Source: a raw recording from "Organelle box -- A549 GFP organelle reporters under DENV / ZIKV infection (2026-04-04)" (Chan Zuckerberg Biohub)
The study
Live human A549 lung adenocarcinoma lines, each carrying one GFP-tagged organelle marker, were imaged in 3D every 6 h on a spinning-disk confocal, uninfected or with Dengue or Zika virus. For this marker there is one well per condition; fields of one well may overlap and are not independent replicates.

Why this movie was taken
It is one of 9 Zika fields (well C3) for this marker in a systematic organelle collection, not chosen for any event. Left: GFP-tagged NCLN, an endoplasmic reticulum marker, as a maximum projection that may not span the whole cell depth (gamma 0.7, fixed contrast, brightest parts can saturate). Right: label-free phase, one plane, reconstructed from brightfield. Scale 0.352 µm per pixel. Five frames, at 0, 6, 12, 18 and 24 h after the first; filming began a few hours after virus was added, exact delay and dose not given. No channel reports which cells are infected, and the machine-predicted nucleus and membrane channels are not shown. Cells can move, divide or detach unseen between frames. Bleaching, drift and focus are uncorrected.

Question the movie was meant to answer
Over 24 h in the Zika well, do the distribution or brightness of the ER marker, or the shape and number of cells, change, and if so when and in which cells?

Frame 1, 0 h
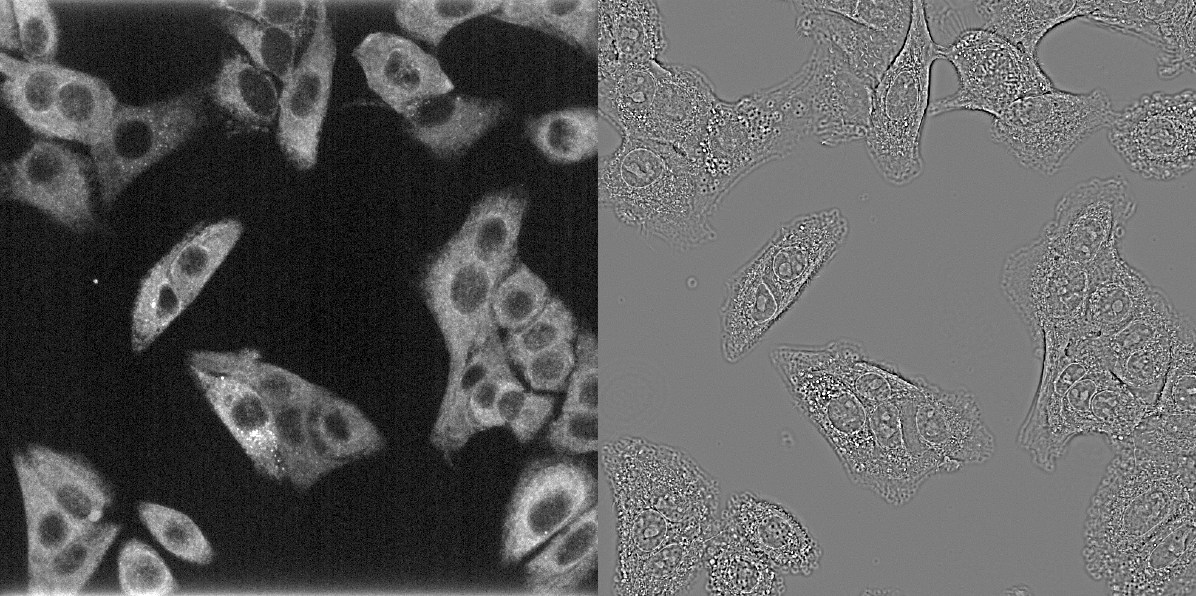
These A549 lung epithelial cells each contain a continuous ER, running from the nuclear envelope through a network of sheets and tubules. NCLN (nicalin) sits in that membrane; other work places it with NOMO and TMEM147 at the translocon that helps insert multi-spanning proteins. Zika depends on the same membrane: its polyprotein is inserted and cleaved there, and its RNA is copied in ER invaginations. In other infected cells this gathers ER beside the nucleus and can cause swelling or death, so the experiment asks whether NCLN and cell shape report such remodelling.

A few hours after virus addition, most cells look healthy. They lie spread and attached in islands separated by bare substrate, and NCLN fills their cytoplasm, outlines some nuclei and spares nuclear interiors. Expression differs between neighbours, so brightness alone cannot mark infection. One cell in the central island stands out: bright puncta cluster beside its nucleus, and its cytoplasm is coarsely granular in phase. These could be ER-derived aggregates, lysosomes holding tagged protein, or autofluorescence; early infection is possible but unproven. An upper-left cell contains many round vesicles in phase, so some heterogeneity already exists at this baseline, which is not a pre-infection state.

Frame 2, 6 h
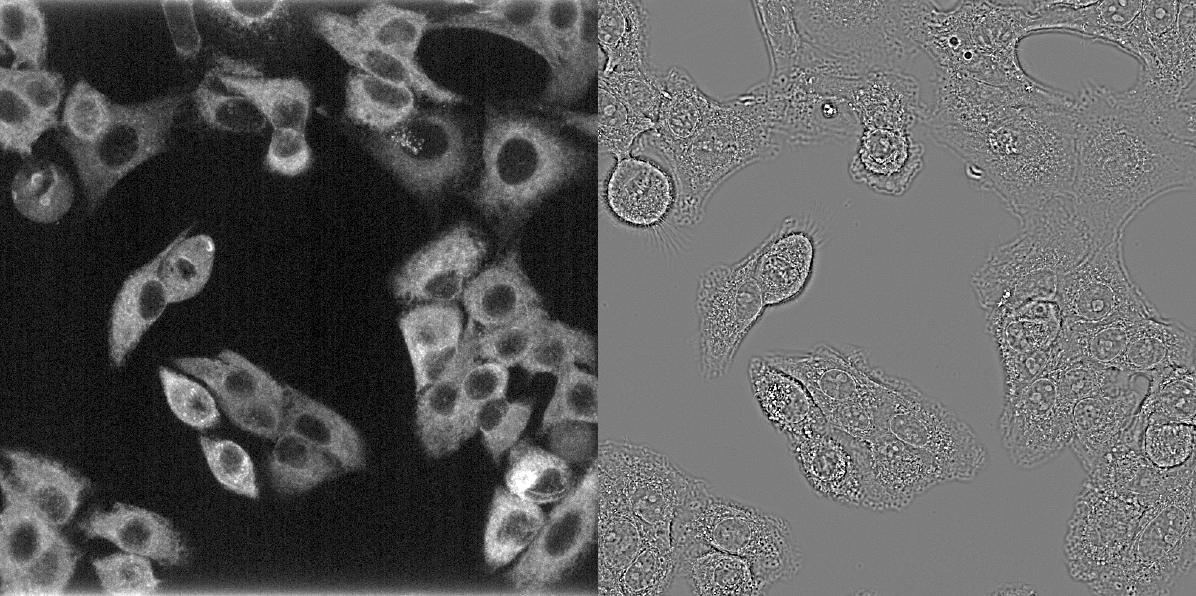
Over these 6 h the population mainly keeps growing and rearranging, with no shared ER collapse or cell loss that would suggest Zika damage. An upper-left cell has rounded up, anchored by fine retraction fibres, with a bar across its middle in phase that is probably a metaphase plate. NCLN stays in the membrane around a darker central zone, consistent with mitotic ER being kept out of the spindle. One cell of the isolated pair is also rounding, perhaps to divide, although early injury can look similar.

Where the punctate cell sat at the edge of the central island, there are now two compact, NCLN-rich cells. They are probably its daughters, and the large perinuclear cluster has gone. Division could have diluted or dispersed it, which weakens the idea of a growing viral ER compartment. Puncta are now conspicuous in a dim cell of the upper island, where they coincide with a knot of coarse granules in phase at the edge of the nucleus, so they may be vesicles or taken-up debris rather than ER.

One lower-right cell has packed NCLN into a very bright mass on one side of its nucleus. Phase shows no rounding there; the rounded cell just above it is a different, dim one. The dense side is therefore not simply a rounded cell seen in projection, though local thickness could still contribute, and one such cell does not identify infection.

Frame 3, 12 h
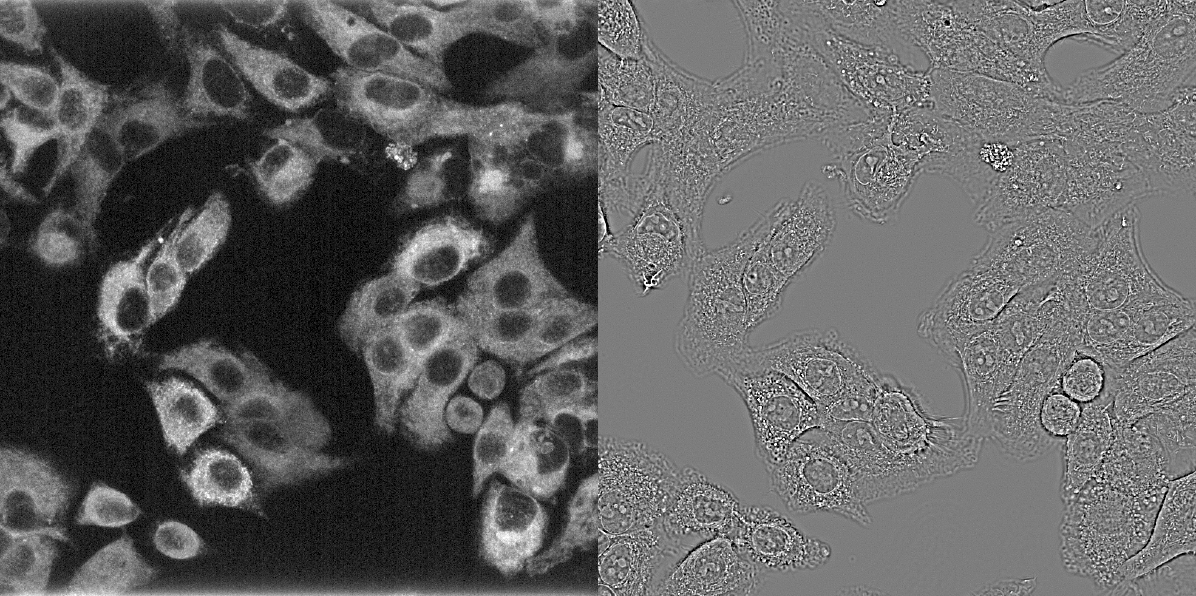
In a minority of cells the ER has now been gathered into dense masses, while the population as a whole is still proliferating. The clearest case is in the upper island, where cells that filled their cytoplasm evenly with NCLN at 6 h now hold two compact bright patches, about 40 and 70 µm². Thin NCLN strands and dark hollows lie around them, as if membrane had been drawn inward from the rest of the network. A lower-right cell likewise packs NCLN in a crescent against its nucleus. In other infected cells flaviviruses concentrate the ER into perinuclear replication compartments of 50-300 µm² (PMC10754076), so these cells are the best candidates for Zika remodelling so far. No viral marker confirms it, and stress could also cluster ER.

Most cells keep a reticular, nucleus-excluding ER, and the islands have spread toward one another. The rounded cell of the isolated pair has been replaced by two cells with smaller nuclei and clear NCLN rims, so its rounding was probably mitotic. Two small, round, adjoining cells in the right island look like fresh daughters, and a central-island cell is retracting on fibres, perhaps to divide.

The two compact NCLN-rich cells have re-spread and enlarged, as daughters would. Their ER stays bright and coarsely granular with no large perinuclear cluster. In the upper island, the knot of granules seen at 6 h is now brighter in NCLN and more refractile, and could be a shed cell remnant or vesicles holding tagged protein.

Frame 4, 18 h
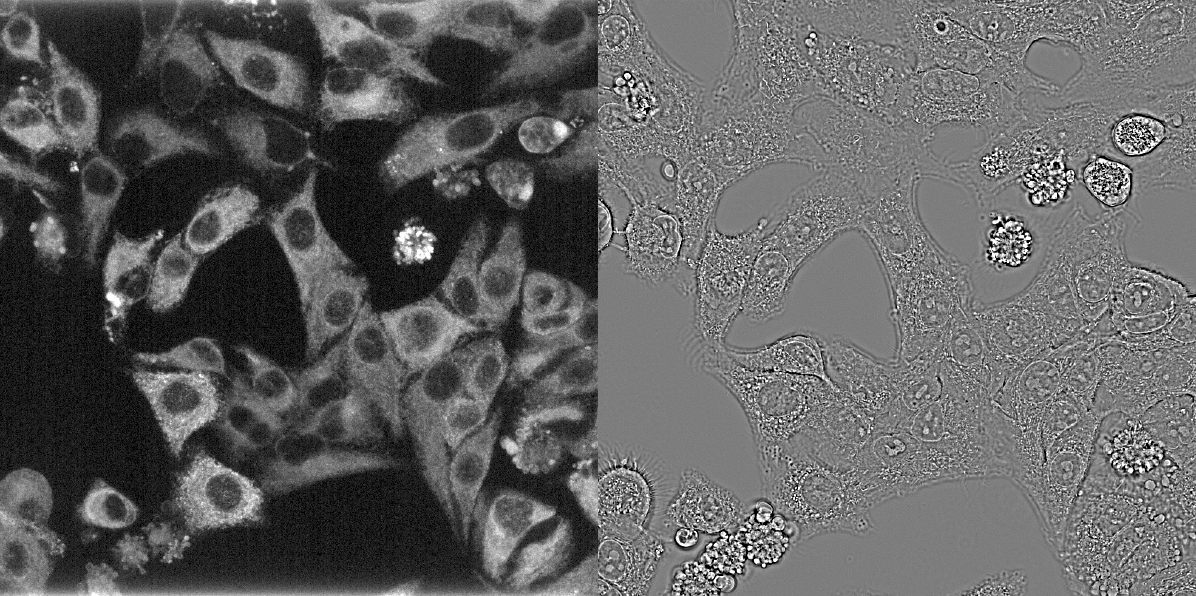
Cell death has now become widespread. Blebbed, granular bodies have appeared in the upper and right islands, at the upper left and among the lower-left cells, in a pattern that looks apoptotic; strongly refractile material has risen from under 1% of the field to about 5%. In several bodies NCLN has broken from a network into separate blobs, so the ER is probably fragmenting along with the cell. A very bright remnant on bare substrate may be the NCLN-rich cell that lay nearby at 12 h, or debris that drifted there.

In the upper island, cells with concentrated NCLN patches at 12 h seem to match two now-rounded cells that carry bright NCLN caps. A blebbed body also lies where NCLN-rich lower-right cells sat. ER clustering may therefore precede detachment, as late Zika infection could cause. Crowding alone is a poor explanation, because uninfected fields become more crowded without such an outbreak of blebbed bodies.

Most survivors still have a reticular ER and intact nuclear rims. They have spread and bridged islands, and the round daughter pair has probably flattened into two small-nucleated cells. A lower-left cell has rounded on a fringe of retraction fibres without blebbing, so it is more likely entering division than dying. Yet the area filled by NCLN-bearing cytoplasm has stopped rising, so losses now roughly offset growth. The damage is patchy, and without an infection marker no single death can be assigned to virus.

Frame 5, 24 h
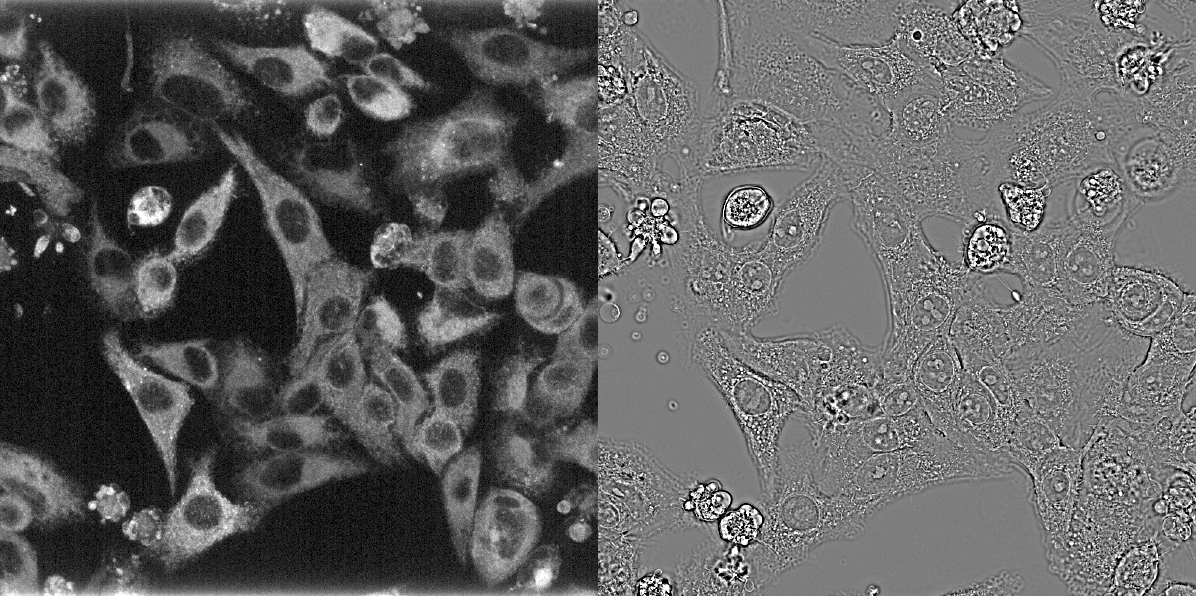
Death continues cell by cell, and refractile bodies and remnants now take up about 7% of the field, while most attached cells keep an ER network and clear nuclear interiors. The two capped, rounded cells of the upper island have probably gone on to die: granular bodies lie there now and the bright NCLN caps are gone, perhaps through membrane breakdown or loss of the cells. This supports clustering before death in that spot, but not its cause. New candidates have appeared: one upper-island cell holds a soft NCLN patch beside its nucleus, and a small lower-right cell is filled by a very bright mass.

Beside the left-hand pair, a newly rounded, NCLN-bright cell has a lumpy ER pierced by dark holes. It may be the neighbour that carried a bright edge at 18 h, and vacuolating injury fits better than orderly mitosis. In the central island, coarse dark and refractile vesicles have gathered beside one nucleus in phase without a matching NCLN cluster, so they are probably not dense ER; they could be swollen lysosomes or engulfed debris.

The coarsely granular NCLN-rich cell in the lower-left part of the central island has narrowed into a tapered shape with a few discrete puncta, but no perinuclear mass. Early remodelling is therefore still unproven there. Over 24 h, the clearest change is patchy death after 12 h, preceded in a few cells by ER clustering, with no ER rearrangement shared by all cells. Uninfected fields show no comparable rise in death, so Zika is the likely driver, although one well per condition cannot exclude a well effect.

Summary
A549 cells keep one continuous ER that makes membrane proteins, and NCLN sits in it near the translocon. Zika is known to build its proteins and copy its RNA on this membrane. At 0 h, most cells were spread in islands with a reticular ER around dark nuclei, though one already had a perinuclear cluster of bright puncta. Through 6 and 12 h, the population mainly proliferated: cells rounded, probable daughters appeared and re-spread, and the islands approached one another. One lower-right cell held a dense one-sided NCLN mass at 6 h. By 12 h, upper-island cells had gone from an even ER to compact patches among thin strands and dark hollows. By 18 h, blebbed, apoptotic-looking bodies had appeared in several places, many with NCLN broken into blobs, while survivors bridged the islands. At 24 h, death continued cell by cell, and one newly rounded cell had a lumpy ER pierced by holes. Most attached cells still had an ER network and intact nuclear rims. Growth was offset by death from 12 h on, without a shared ER collapse.

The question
Largely answered for the field, not for single infected cells. NCLN distribution changes in a minority: a dense mass in one cell at 6 h, compact patches at 12 h, bright caps on two rounded upper-island cells at 18 h, and fragmented or vacuolated ER in dying cells at 18 and 24 h. Typical NCLN brightness falls by about 12% over 24 h, but uninfected fields fall by 8-15%, so this is not a viral effect. Shape changes first through division and spreading, then through rounding and blebbing from 18 h. Refractile material, mostly dying cells by then, rises from under 1% of the field at 12 h to 5% at 18 h and 7% at 24 h. Two other Zika fields reach 3-6%; three uninfected fields stay at or below 1.5%. The area filled by NCLN-bearing cells is flat from 12 to 24 h here, but grows by 14-29% in uninfected fields. Cells were not counted one by one. The contrast makes Zika the likely cause, but there is one well per condition and no frame identifies infected cells.

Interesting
1. Two NCLN-rich, coarsely granular cells, probably daughters of the punctate 0 h cell, stay attached through 24 h. They may inherit high expression or altered lysosomes. Uninfected cells can carry similar puncta, so puncta alone are a poor sign of infection. Confidence is moderate for persistence, lower for kinship. Frequent imaging with a lysosomal dye and a second ER marker would test this.

2. NCLN gathers to one side in upper-island cells at 12 and 18 h, and granular bodies lie there at 24 h. Another field of the same well shows the pattern more fully: dense NCLN masses among thin strands and dark hollows from 12 h, in cells that are still spread, so rounding does not explain it. In the uninfected fields viewed, a few dim cells have lopsided ER, but none has such dense masses. In A549 cells Zika replication sites gather on one side of the nucleus in about 80% of infected cells by 24 h (PMC13288479). Confidence is moderate that this is viral remodelling, low to moderate that it leads to death. Imaging every 10 minutes with caspase and viral double-stranded RNA or NS3 readouts would show the order.

3. A right-island cell at 18 and 24 h shows nested, ring-like NCLN outlines: a round inner body with its own nucleus, and a flattened second nucleus pressed against it. This could be one cell engulfing another, but overlapping cells would look similar in projection. Similar ringed cells occur in uninfected fields, so it need not involve virus. Confidence is low to moderate. The original z-stack, with membrane and nuclear labels, could separate these.

